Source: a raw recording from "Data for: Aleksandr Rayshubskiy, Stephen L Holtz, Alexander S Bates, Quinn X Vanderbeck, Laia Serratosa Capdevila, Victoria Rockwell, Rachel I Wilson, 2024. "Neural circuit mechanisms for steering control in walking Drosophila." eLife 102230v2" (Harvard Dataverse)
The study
The paper concerns neural circuits that control steering in walking Drosophila. This part of the deposit is two-photon volumetric imaging of the central complex in living flies, inferred to be tethered on a ball: 177 trials of 60.5 s from four experimental and four control flies.

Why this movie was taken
It is one trial of many (experimental fly 19, trial 18), not chosen for what it shows. From file labels, E-PG compass neurons are inferred to express the calcium indicator GCaMP6f, and P-EN1 neurons the ATP-gated channel P2X2, so that puffs (presumably ATP) would activate P-EN1; controls lack the P-EN1 driver. Top: green, inferred GCaMP6f; magenta, red detector, source unknown. Bottom: green dF/F of the same field, black-red-yellow-white for 0 to 2.6, relative to each pixel's 20th percentile. Inferred puffs at 13.9, 22.8, 45.9 and 59.3 s; substance, dose and site are not recorded. 250 frames, 0.2421 s each, 0 to 60.5 s. Each frame averages 3 volumes of 16 planes, so depths overlap. Spatially smoothed; no motion correction, so brain movement can alter dF/F. Neuropil (possibly the ellipsoid body, seen obliquely), orientation and scale are not established; walking is not shown.

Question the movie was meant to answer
Does the green signal change over the trial, where, and does any change relate in time to the puffs?

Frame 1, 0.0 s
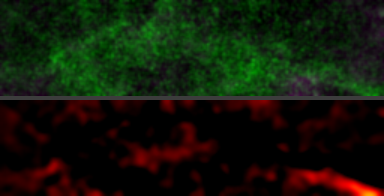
The E-PG neurons are the fly's compass cells. In other work, each E-PG has dendrites in one wedge of the ring-shaped ellipsoid body and sends an axon to the protocerebral bridge. Recurrent excitation and broad inhibition confine activity to one bump, whose position tracks heading. P-EN1 neurons combine bridge input with turning signals and project back to the ellipsoid body with an offset, so they push the bump around as the fly rotates (PMC5440168). Here, ATP puffs should open P2X2 channels in P-EN1, depolarise them and, through their synapses, shift or re-form E-PG activity. GCaMP6f would report this as a calcium rise that fades within roughly a second once firing stops.

Before the first puff, the E-PG arbors show a modest, uneven calcium level. GCaMP6f fluorescence fills a broad arched neuropil, possibly part of the ellipsoid body, yet most of it lies near its own baseline, with weak patches at its centre and one flank. The exception is a narrow strip running outward from the other flank, probably a bundle of neurites. Its raw fluorescence is not unusually bright, so its high dF/F mostly means that the brain is displaced and the strip has moved onto tissue that is normally dim. A single frame cannot identify a heading bump, and any activity here is spontaneous with respect to the puffs.

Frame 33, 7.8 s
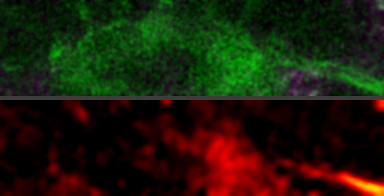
The E-PG population now concentrates its calcium in one sector, the flank of the arch nearest the outgoing strip. Activity stayed weak and patchy until about 6 s, spread as a faint band over the arch's top and centre into this flank from 6.6 to 7.3 s, and settled into a compact patch by 7.8 s, with dF/F approaching 1. Raw GCaMP6f brightens in the same place while the arch keeps its outline, so calcium entry into active E-PG arbors explains this better than brain movement alone.

The first puff is still 6 s away, so this rise is spontaneous. Probably recurrent excitation is building a bump while inhibition holds the rest of the ring down, perhaps as the fly turns, but without walking data or a mapped ring, heading cannot be read from it.

The brain itself jerks briefly about every 1.4 s, displacing the outgoing neurites and lighting up the arch's far lower edge each time, perhaps because the fly is contracting muscles in its head. The neurites' dF/F stays high throughout, but their raw brightness does not rise, so this signal is displacement more than calcium.

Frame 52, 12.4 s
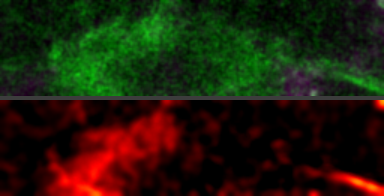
The E-PG population has moved its calcium peak to the opposite side of the arch, still before the first puff at 13.9 s. The earlier patch thinned toward the arch's centre by 8.5 s and had faded into weak, scattered signal by 9.2 s, a decline compatible with GCaMP6f decay once firing drops. Activity stayed weak, with a small rebound near 9.8 s, until 11.2 s, when the lower edge of the far flank flashed to a dF/F of about 2, with matching raw brightening and no displacement of the neurites. That flash had largely gone by 11.7 s. A patch then appeared between the far flank and the arch's top, and by 12.4 s a band from the lower far flank to the centre was well above baseline, with a nearly unchanged arch outline.

The near flank is now close to baseline, as expected if inhibition permits one dominant bump. The fly probably turned. Because the far side first became active at the border of the field, the bump may have come through the cropped part of the neuropil, though it could also have collapsed and re-formed.

The outgoing neurites keep a high dF/F while the adjacent flank falls silent, without being brighter in raw fluorescence, so this is probably their displaced position and not activity.

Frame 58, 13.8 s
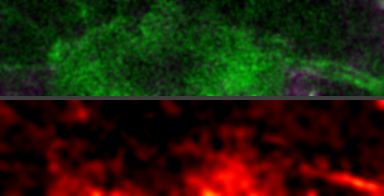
The E-PG population has handed its calcium peak back to the flank nearest the outgoing strip. From 12.4 to 12.9 s activity drained from the arch's centre and gathered at the lower edge of the far flank. That flank dimmed from 13.1 s, while the near flank rose faintly at its own lower edge by 13.4 s, then strongly by 13.8 s, with matching raw GCaMP6f brightening.

Because the arch's top stayed near baseline, the bump probably travelled through the cropped part of the ring, if this is the ellipsoid body. A jump, with the new bump suppressing the old, would also fit. The weak signal on both flanks at 13.4 to 13.6 s could be slow GCaMP6f decay rather than two firing bumps.

This shift began about half a second before the inferred 13.9 s puff, so P2X2 activation probably did not start it, unless the logged time lags the real puff; a fast turn is plausible. The current frame may overlap the puff, and later near-flank growth must be judged against this existing rise.

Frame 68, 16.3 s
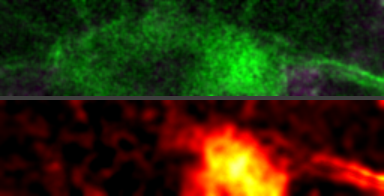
The E-PG population has built its strongest calcium peak so far, just after the 13.9 s puff. By 14.3 s, dF/F in the lower part of the near flank had jumped from about 1 to the top of its scale, with raw GCaMP6f brightening to match, while residual far-flank signal faded. That timing suits ATP opening P2X2 in P-EN1, which then excite E-PG, and stronger inhibition could silence the far side. But the rise began before the puff, so the puff may only have amplified or coincided with a spontaneous bump.

The peak held at the lower edge through 15.1 s, then by 15.6 s lay higher in the flank, with less signal at the edge. After a dip at 15.8 s, it was strong again at 16.3 s, reaching toward the arch's centre. The bump is probably moving along the ring, as offset P-EN1 input or a turn would cause. The dip reversed within half a second, so brain movement may contribute to it.

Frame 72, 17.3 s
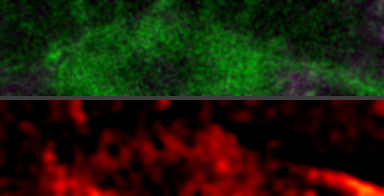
The E-PG population is losing its strong peak about 3 s after the puff. The near flank held near the top of its range at 16.5 s, then fell steeply from 16.8 s, leaving only weak, diffuse signal by 17.3 s, with raw GCaMP6f dimming to match. Such a fast fall suggests that firing there largely stopped and the indicator decayed, probably as P-EN1 drive waned, inhibition grew or the fly turned.

The far flank rose modestly along its lower edge from 16.8 s, while the arch's centre stayed weak. A new bump may be forming there, perhaps reached through the cropped part of the ring. The peak did climb a little further up the near flank at 16.5 s as its lower edge weakened, but it faded there without reaching the arch's top, so travel round the top is at most partial.

The outgoing neurites blurred and shifted at 17.0 to 17.3 s, so the brain probably moved or changed focus, which may exaggerate the drop.

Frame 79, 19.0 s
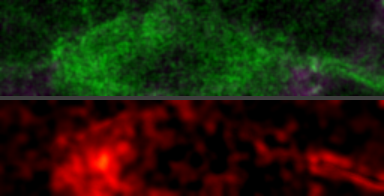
The E-PG population has re-formed its calcium peak in the far flank, opposite the sector that was strongest after the puff. The near flank's residual signal faded to near baseline by 18.0 s and stayed there after the outgoing neurites came back into focus as parallel lines, so its earlier drop was mostly real and not a focus artefact.

The far flank held only modest, fluctuating activity from 17.5 to 18.7 s, then rose abruptly at 19.0 s to a dF/F a little above 1, with raw GCaMP6f brightening to match. Probably activity there stayed weak until recurrent excitation outweighed inhibition, or the fly turned. A brief, diffuse signal through the arch's centre at 17.5 to 17.7 s leaves travel over the top possible, alongside a route through the cropped part or a jump.

This rise comes 5 s after the puff and resembles the spontaneous far-flank peak at 12.4 s, so it needs no direct P-EN1 drive, though a delayed network effect remains possible.

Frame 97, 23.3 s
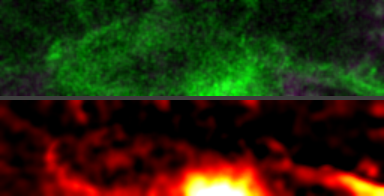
The E-PG population has switched its calcium peak from the far flank to the lower, inner part of the near flank, within about half a second of the 22.8 s puff. The far flank had weakened by 20.4 s, then spontaneously built a strong bump, at its lower edge by 21.1 s and higher in the flank by 21.6 s. It dipped at 22.6 s while the brain shifted, but was strong again at 22.8 s, with the near flank still at baseline. At 23.1 s both flanks were active together; by 23.3 s the near flank saturates the dF/F scale, with matching raw GCaMP6f brightening, and the far flank has collapsed.

The two sectors overlapping, with nothing over the arch's top, fits P-EN1 drive igniting a second bump while inhibition shuts down the first, better than one bump sliding across. Both puffs have now been followed by near-flank peaks, and this one lacks the visible head start of the first. That strengthens the case that P-EN1 drives this sector, although a coincident turn, or entry through the cropped part of the ring, remains possible.

The outgoing neurites merged and brightened from 21.9 s, before the puff, and have now shifted. Brain movement probably contributes there, but poorly explains the compact near-flank surge.

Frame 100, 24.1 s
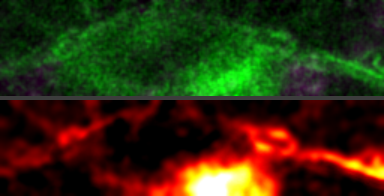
The E-PG population is holding its calcium peak in the lower near flank more than a second after the 22.8 s puff. Its core stays at the top of the dF/F scale from 23.3 to 24.1 s, with raw GCaMP6f equally bright, while the last activity along the far flank's lower edge fades and the arch's interior stays near baseline. Sustained P-EN1 drive plus E-PG recurrent excitation probably maintain this bump while inhibition keeps the rest down, though slow indicator decay would also prolong it.

The peak now reaches slightly higher and farther outward, but this is weak evidence of bump travel. Over the same interval the outgoing neurites sharpen into a single strand, a small loop resolves at the near flank's shoulder, and a thin line appears along the far flank's outer edge. The structure in the red detector shifts too, so the brain probably moved or changed focus. The loop and edge signals therefore need not be new calcium activity.

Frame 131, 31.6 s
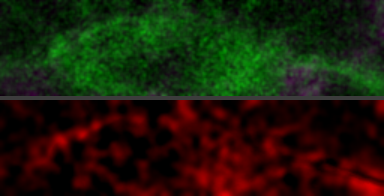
The E-PG population is letting its post-puff bump run down in steps, with brief losses to the far flank but no lasting handover. The near flank stayed very strong at 25.3 to 25.5 s, then collapsed within one frame at 25.8 s as the far flank's lower part flashed to a dF/F above 1. By 26.5 s the near flank had recovered to about 1 and the far side had faded. A weaker exchange occurred at 28.4 s, before the near flank partly recovered again at 29.2 s and faded to weak, scattered signal by 31.6 s, with raw GCaMP6f following each change.

This alternation suggests that two sectors compete through shared inhibition, one rising whenever the other weakens. Calcium lasting more than 7 s after a peak outlives simple GCaMP6f decay, so some firing probably continued. P-EN1 drive may have waned first, leaving recurrent excitation to hold a weaker bump, although lingering ATP or a steady heading would also fit.

The brain did not shift at 25.8 or 28.4 s, so those exchanges are probably neural. The shoulder loop and outgoing neurites brightened with the flank at 29.2 s, then lost their signal as the neurites shifted by 31.6 s, so movement or defocus probably exaggerates the final drop.

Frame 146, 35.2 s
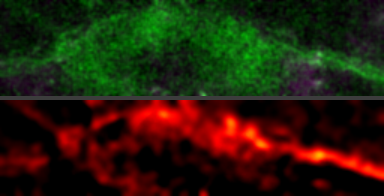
The E-PG population is building a spontaneous peak across the arch's top and upper near flank, more than 12 s after the last puff. The lower near flank kept patchy activity at 32.1 s, then fell to baseline by 32.8 s, ending the post-puff bump. Activity dipped overall around 33.5 s, with a modest rise in the lower far flank through 34.0 s. The arch's top strengthened by 34.5 s, and by 35.2 s the upper near flank joined it at a dF/F above 1, with raw GCaMP6f brightening there.

Recurrent excitation is probably re-forming a bump, and this sequence is compatible with weak travel over the arch's top, perhaps during a turn. No puff is needed to explain it.

Brain movement probably contributes. The outgoing neurites regained strong signal within half a second of 31.6 s, thin lines outline the arch's upper border, and a spot visible in both detectors appears at the lower edge. The broad upper near-flank rise is therefore more convincing than the edge signal.

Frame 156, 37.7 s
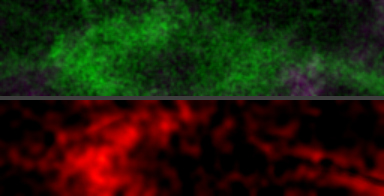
The E-PG population is moving its calcium peak from the upper near flank over the arch's top and into the far flank, without a recent puff. From 35.7 to 36.4 s, activity stretched in a band from the top down the near flank. The near-flank part then weakened while the top concentrated into a single patch with dF/F well above 1 by 37.2 s, and raw GCaMP6f brightened there. By 37.7 s the top had dimmed and the far flank had risen to just under 1, also visible in raw fluorescence.

This ordered sequence is the clearest evidence so far of a bump travelling between neighbouring sectors, probably as a turn shifts excitation along the ring and inhibition clears the trailing side.

The last step is less certain. At 37.7 s the outgoing neurites blur and dim and the arch's outline softens, so brain movement or defocus probably exaggerates the loss at the top. It explains the far-flank rise less well, but sustained activity there is needed to confirm the handover.

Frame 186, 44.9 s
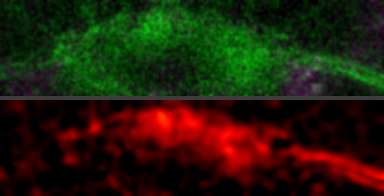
The E-PG population has let its far-flank bump fade, flashed briefly at the arch's top and, after a weak interval, built a new peak across the arch's top and into the near flank, about 1 s before the 45.9 s puff. Far-flank activity persisted at 38.9 s and reached dF/F above 1 at 39.6 s, which supports the handover at 37.7 s. As it faded, the arch's top jumped within one frame to nearly 2 at 40.3 s, then spread back into the far flank by 40.8 s and was mostly gone by 41.3 s. Modest activity in the lower near flank at 41.3 s and across the arch at 42.5 s did not hold, but by 44.9 s a broad band had reached dF/F of about 1 or more, with matching raw GCaMP6f brightening and a quiet far flank.

The brief flash, away from any puff, suggests a short burst of E-PG firing that recurrent excitation could not sustain. The later band is probably a re-formed bump, perhaps during a turn; the weak interval hides its route. The neurites kept their position during the flash, so movement does not explain it.

Because the near flank is already partly active, a rise there after the next puff would be weaker evidence for P-EN1 drive; the lower inner sector, still quiet, is the cleaner test.

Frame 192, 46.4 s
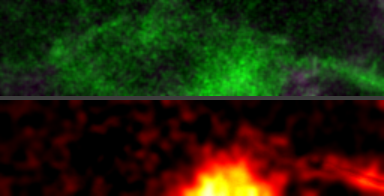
The E-PG population has abruptly switched its calcium peak from the arch's top to the lower near flank, within about half a second of the 45.9 s puff. Before the puff, activity gathered at the top and the adjoining upper near flank, peaking around 45.2 to 45.4 s, then weakened from 45.7 s. The lower near flank stayed near baseline and was still only faintly active at 46.2 s, but at 46.4 s its dF/F nears the top of the scale, with matching raw GCaMP6f brightening, while the top is almost silent.

The quiet lower sector makes this a clean test. All three puffs so far have been followed by peaks in this sector, strengthening the case for P-EN1 drive. No intermediate position appears, so excitation probably started a new bump while inhibition finished off the fading one, though travel faster than the frame interval, or entry from the cropped part of the ring, remains possible.

The neurites shift again, so brain movement may exaggerate the top's final loss. Only control flies could exclude ATP or puff effects that do not need P2X2.

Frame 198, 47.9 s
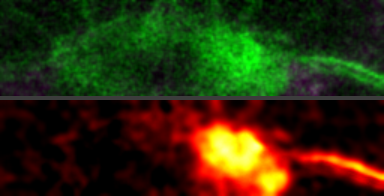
The E-PG population first strengthens its post-puff calcium peak, then moves it up the near flank toward the arch's top. From 46.7 to 47.1 s the bump saturates the dF/F scale from the lower edge upward. Its core then climbs through 47.4 and 47.6 s, and by 47.9 s it lies in the mid to upper flank, slightly weaker, while the lower inner edge has dropped sharply and only a small patch remains at the outer edge. Raw GCaMP6f follows the same path.

Continuous movement with a clearing trailing side fits travel between neighbouring sectors, as offset P-EN1 input or a turn would cause, with inhibition silencing the sector left behind. A similar upward shift followed the first puff.

The outgoing neurites brighten with the bump, to nearly twice their usual raw level at 47.1 to 47.4 s, and dim as it weakens, so they probably belong to the same active cells. The shoulder loop sharpened and faded, suggesting some brain movement, but the arch and neurites moved far less than the bump.

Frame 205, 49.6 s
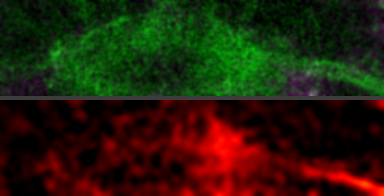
The E-PG population stalls its post-puff bump in the upper near flank, then lets it collapse about 3.7 s after the 45.9 s puff. As the lower outer patch faded, the core strengthened to the top of the dF/F scale by 48.4 s and stretched toward the arch's top by 48.6 s. That extension then drew back, leaving a shrinking core at 49.3 s and only diffuse signal below 1 by 49.6 s, with raw GCaMP6f dimming to match and a little activity returning to the lower near flank.

P-EN1 drive probably waned, leaving recurrent excitation too weak to hold the bump against inhibition. The first puff's bump fell at a similar delay, the second's much later, so network state or heading probably also sets its lifetime.

The last drop roughly halves the upper-flank signal within a quarter second. GCaMP6f itself can fall that fast once firing stops (PMC5138832), so E-PG firing there probably ended abruptly. The travel toward the top seen at 47.9 s did not complete, and the faint, scattered far-flank signal is not yet a handover.

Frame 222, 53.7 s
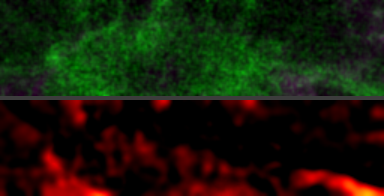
The E-PG population keeps a weak, unstable bump in the near flank for several seconds, then loses it by 53.7 s without a clear successor. After dimming at 50.3 s, the mid to lower near flank rebounded to dF/F above 1 at 51.0 s, with raw GCaMP6f brightening, so the collapse reported at 49.6 s was incomplete. Activity then spread thinly, forming a band from the arch's top down the near flank at 52.2 s. Recurrent excitation probably sustained this activity as P-EN1 drive waned, with inhibition too weak to sharpen it into one compact peak.

By 53.7 s the top and near flank are near baseline, while the far flank's lower edge reaches about 1, with modest raw brightening. A handover is possible, but brain movement probably contributes substantially: from 53.0 s the outgoing neurites blur and merge, and signal falls outside the arch's upper border but rises along its lower edge. Far-flank activity must persist to be convincing.

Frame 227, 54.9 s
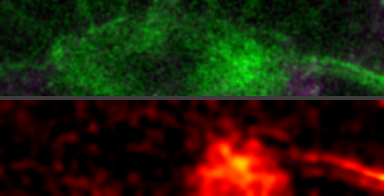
The E-PG population re-forms a strong calcium peak in the near flank without a puff, 9 s after the last one and over 4 s before the next. A first rise in its lower part at 54.2 s faded by 54.4 s. At 54.7 s the lower edges of both flanks were weakly active, then by 54.9 s the near flank jumped to dF/F well above 1, with matching raw GCaMP6f brightening, and the far flank fell to near baseline. Probably the two sectors competed until recurrent excitation favoured one and inhibition silenced the other, though a bump entering from the cropped part of the ring, perhaps during a turn, would also fit.

The far-flank handover suggested at 53.7 s gains little support: that edge signal had largely gone by 54.2 s, as the neurites resolved again into parallel lines, so brain movement probably contributed to it.

This surge tempers the puff evidence, because near-flank peaks can arise within a quarter second spontaneously. It is much smaller, though: the lower near flank averages about 0.8 here, against 2.0 to 2.4 at the three post-puff peaks, so strength separates them better than abruptness.

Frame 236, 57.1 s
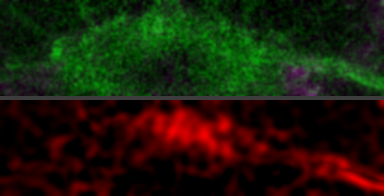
The E-PG population moves its spontaneous bump from the lower near flank up to the arch's top, about 2 s before the last puff. The strong peak at 54.9 s dropped to dF/F near 1 by 55.4 s and lost its lower edge, then thinned into a weak band reaching the top by 55.6 to 55.9 s. The upper near flank recovered to nearly 1 at 56.4 s, and by 57.1 s activity centred on the top. Raw GCaMP6f dims clearly in the near flank but brightens only slightly at the top.

The order fits travel between neighbouring sectors, probably during a turn, with inhibition clearing the trailing side; the weak interval also allows partial collapse and re-formation. The outgoing neurites hold nearly the same position throughout, so brain movement is unlikely to explain the shift.

Similar travel without a puff means the upward shift at 47.9 s need not reflect P-EN1 drive. The lower near flank is now quiet, a useful baseline if it stays so.

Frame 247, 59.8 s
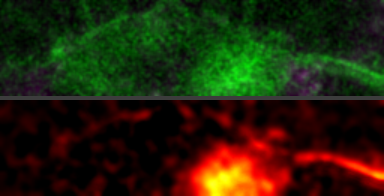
The E-PG population builds a fourth post-puff calcium peak in the lower near flank, within about half a second of the 59.3 s puff. Before it, activity at the arch's top faded by 57.6 s, then the mid to upper near flank rose to dF/F well above 1 by 58.1 s. That bump slid down the flank as it weakened, leaving only a modest patch along the lower edge at 59.3 s. By 59.8 s the same sector reaches about 2, with matching raw GCaMP6f brightening, while the rest of the arch is near baseline.

All four puffs have now been followed by near-flank peaks, consistent with P-EN1 drive. However, the quiet baseline hoped for at 57.1 s did not hold: a spontaneous bump was already passing through, so the puff may have amplified it, or it may have returned from the cropped part of the ring.

The outgoing neurites merge into one strand and the arch's border sharpens, so the brain probably moved, which poorly explains this broad surge.

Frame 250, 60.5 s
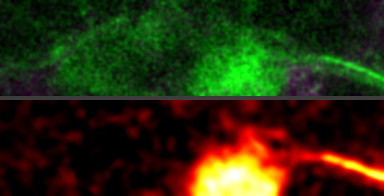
The E-PG population keeps strengthening its post-puff bump in the lower near flank until the recording ends, 1.2 s after the 59.3 s puff. Its dF/F climbs steadily from about 2 to the top of the scale and fills more of the sector outward and upward, with matching raw GCaMP6f brightening, while the far flank and top stay near baseline. This is the pattern expected if P-EN1 drive and E-PG recurrent excitation reinforce one sector while inhibition holds the rest down; slow calcium accumulation in the indicator would also prolong the rise.

The core's slight ascent hints at travel, but the trial ends before it could be confirmed. The shoulder signal and outgoing neurites brighten together with the surge, the neurites to about 1.6 times their usual raw level. They probably carry calcium in the same active cells, with small brain movement adding to it.

Across the trial, all four puffs precede near-flank peaks of 2.0 to 2.4 averaged over the lower sector, at least twice any peak there away from puffs. Two puffs met activity already there. In another trial of this fly all five puffs are likewise followed by peaks here, whereas eight puffs in a control fly without the P-EN1 driver gave no consistent E-PG response. P-EN1 drive is therefore well supported, though one control trial and no walking data leave turns or other effects open.

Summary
E-PG compass neurons share recurrent excitation and broad inhibition, which in other work confine activity to one bump tracking heading. P-EN1 neurons push that bump around the ring. Here E-PG GCaMP6f was mostly weak at first, then peaked spontaneously in the near flank (7.8 s), the far flank (11.2 and 12.4 s) and the near flank again (13.8 s). After the 13.9 s puff, the near-flank peak grew, then collapsed by 17.3 s, and the far flank took over from 19.0 to 22.8 s. The 22.8 s puff was followed by a near-flank bump lasting beyond 29 s, interrupted by brief far-flank activity at 25.8 and 28.4 s. Without a recent puff, activity moved over the arch's top to the far flank (35.2 to 39.6 s) and flashed at the top at 40.3 s. The 45.9 s puff preceded a lower near-flank peak that climbed the flank and had largely dispersed by 49.6 s. Smaller spontaneous near-flank bumps followed at 54.9 and 58.1 s. After the 59.3 s puff, the same sector strengthened until the end. Inhibition probably kept other sectors quiet, but heading is unknown.

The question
Yes, with limits on cause. GCaMP6f clearly changes over the trial, mainly in the near flank but also in the far flank and arch's top, with matching raw brightening. All four puffs precede strong near-flank peaks, averaging 2.0 to 2.4 in the lower sector, against at most about 0.8 there away from puffs. The best evidence is 22.8 to 23.3 s and 46.2 to 46.4 s, when this sector was quiet or faint beforehand and activity elsewhere then collapsed. The 13.9 s rise began before its puff, and the 59.3 s puff met residual activity. Spontaneous peaks at 7.8 and 54.9 s show that a puff is not required for weaker activity there. In another trial of this fly, five of five puffs were followed by near-flank peaks, while eight puffs in one control fly without the P-EN1 driver gave no consistent response. This favours P2X2-dependent P-EN1 drive over a bare puff effect. Turns cannot be excluded, and inferred puff times may be inexact: in one other experimental fly both rises began about a second before the logged pulse. Brain movement complicates thin neurites and edges, especially in the first 9 s, more than the compact surges.

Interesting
1. Puffs were followed by peaks in a similar sector whether the bump had been in the far flank (22.8 s) or at the top (45.9 s), and again in this fly's other trial. P-EN1 drive might impose a position rather than a fixed shift, perhaps because ATP reaches only some cells. Confidence is moderate, since the ring is cropped. Moving the pipette while imaging the whole ring would test it.

2. Post-puff bumps lasted very differently: about 3 s, more than 6 s and about 4 s, the long one alternating briefly with the far flank. Network state, heading or ATP clearance could set persistence, and the alternation suggests competition between sectors. The difference is clear, its cause is not. Fixed doses with an ATP dye and walking recordings would separate these.

3. E-PG activity sometimes became weak and diffuse between peaks (9.2 to 11.0 s, 42.7 to 44.4 s) and sometimes flashed for only a frame or two (11.2, 40.3 s), suggesting that the bump collapses and re-forms. Confidence is low, because it could sit outside the field or focus. Motion-corrected whole-ring imaging, with behaviour, would test this.

